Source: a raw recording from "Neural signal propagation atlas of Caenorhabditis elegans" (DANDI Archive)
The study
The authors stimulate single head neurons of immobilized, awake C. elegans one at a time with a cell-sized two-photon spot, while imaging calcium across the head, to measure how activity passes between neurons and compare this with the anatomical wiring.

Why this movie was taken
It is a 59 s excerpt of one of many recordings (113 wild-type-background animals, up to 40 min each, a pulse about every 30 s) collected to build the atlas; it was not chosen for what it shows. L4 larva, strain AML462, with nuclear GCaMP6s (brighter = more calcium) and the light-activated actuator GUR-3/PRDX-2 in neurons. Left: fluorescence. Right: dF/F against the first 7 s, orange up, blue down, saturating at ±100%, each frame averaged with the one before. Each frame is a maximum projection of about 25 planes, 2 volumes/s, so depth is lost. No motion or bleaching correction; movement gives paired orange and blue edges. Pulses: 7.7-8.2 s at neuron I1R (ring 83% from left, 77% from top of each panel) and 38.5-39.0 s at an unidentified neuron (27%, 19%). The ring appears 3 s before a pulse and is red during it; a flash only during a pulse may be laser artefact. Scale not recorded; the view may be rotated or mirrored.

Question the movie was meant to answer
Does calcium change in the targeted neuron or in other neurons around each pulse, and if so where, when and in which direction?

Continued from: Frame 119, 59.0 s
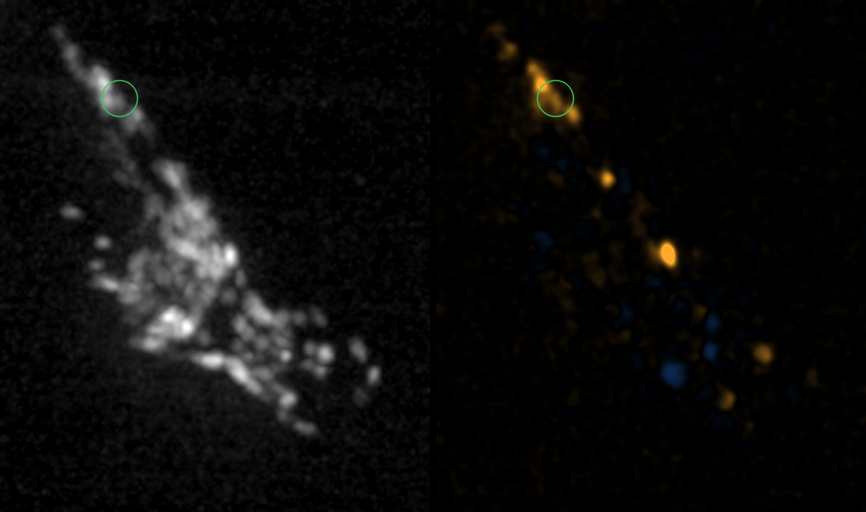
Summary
Head neurons of this worm signal mostly by graded potentials through chemical synapses, gap junctions and neuropeptides, and nuclear GCaMP6s reports the resulting calcium slowly. The network began quiet. I1R brightened during its pulse (8.0 s), but the flash was gone half a second later and spread beyond the nucleus, so it was probably laser light. A rise of about 40-50% then developed from 11.5 s, held from 14 to 20 s and had faded by about 24 s.

From 17.5 s, one neuron at the edge of the main ganglionic mass entered a high-calcium state in two steps, about twice baseline by 20 s and three times by 30 s, and stayed high to the end. Three anterior-ganglion nuclei dimmed one after another without moving sideways, the first already before the I1R pulse.

The second target, probably in the retrovesicular ganglion or ventral cord, showed a small rise from 39.0 s that persisted, then a clear step at 42.0-42.5 s. Neighbours on both sides joined at about 46 s. The group stayed active to about 57 s, then weakened together. No network-wide switch was visible.

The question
Partly. Calcium signal increased at both targets after their pulses: modestly at I1R (11.5-20 s), and more strongly at the second target (small from 39.0 s, clear from 42.5 s, about three times baseline at 48.0 s). The main increases came 3-4 s late, so they are not laser flashes. Similar late rises followed three of ten pulses in five other animals of the dataset, which favours evoked responses, but spontaneous activity remains possible.

No convincing follower of I1R appeared. One nucleus in the four-cell cluster nearest it rose at 9.0-11.5 s, before I1R's own visible rise, and the high-calcium neuron switched on while I1R was raised; either could be coincidence. After the second pulse, a neuron at the near end of the main mass rose from 41.0 s, 2 s after the target, and chain neighbours from about 46 s, still raised at 59.0 s. These are the best candidates for evoked spread, although the first tracked the chain poorly. Calcium fell in the dimmed nuclei, but their changes began before the second pulse and the first before either, so inhibition by a target is unsupported. One trial per target cannot establish causation.

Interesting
1. The chain neurons stay active together for over 10 s, and the target's neighbours keep climbing after the target has levelled off (48.0 to 53.0 s). Gap junctions or shared premotor input could sustain a motor group. The co-activity is fairly sure; its cause is not. Repeated pulses, sham pulses and innexin mutants would test it.

2. One neuron holds high calcium for about 30 s while anterior-ganglion nuclei stay low (38.5, 48.0 and 59.0 s). This could reflect a persistent local state with opposed partners. The active neuron is convincing; the opposition is tentative, since the first nucleus dimmed 10 s before it switched on and depth shifts could contribute. Identifying the cells with NeuroPAL, a calcium-insensitive red reference, and long unstimulated recordings would help.

3. Two nuclei in the four-cell cluster nearest I1R change after its pulse: one rises briefly at 9.0-11.5 s, and another climbs slowly from about 15 s to about 70% above baseline at 59.0 s, long after I1R is back at rest. They might be fast and slow followers of I1R, or active on their own. Confidence is low. Repeated I1R pulses, sham pulses, and the same test in peptide-release mutants would tell them apart.

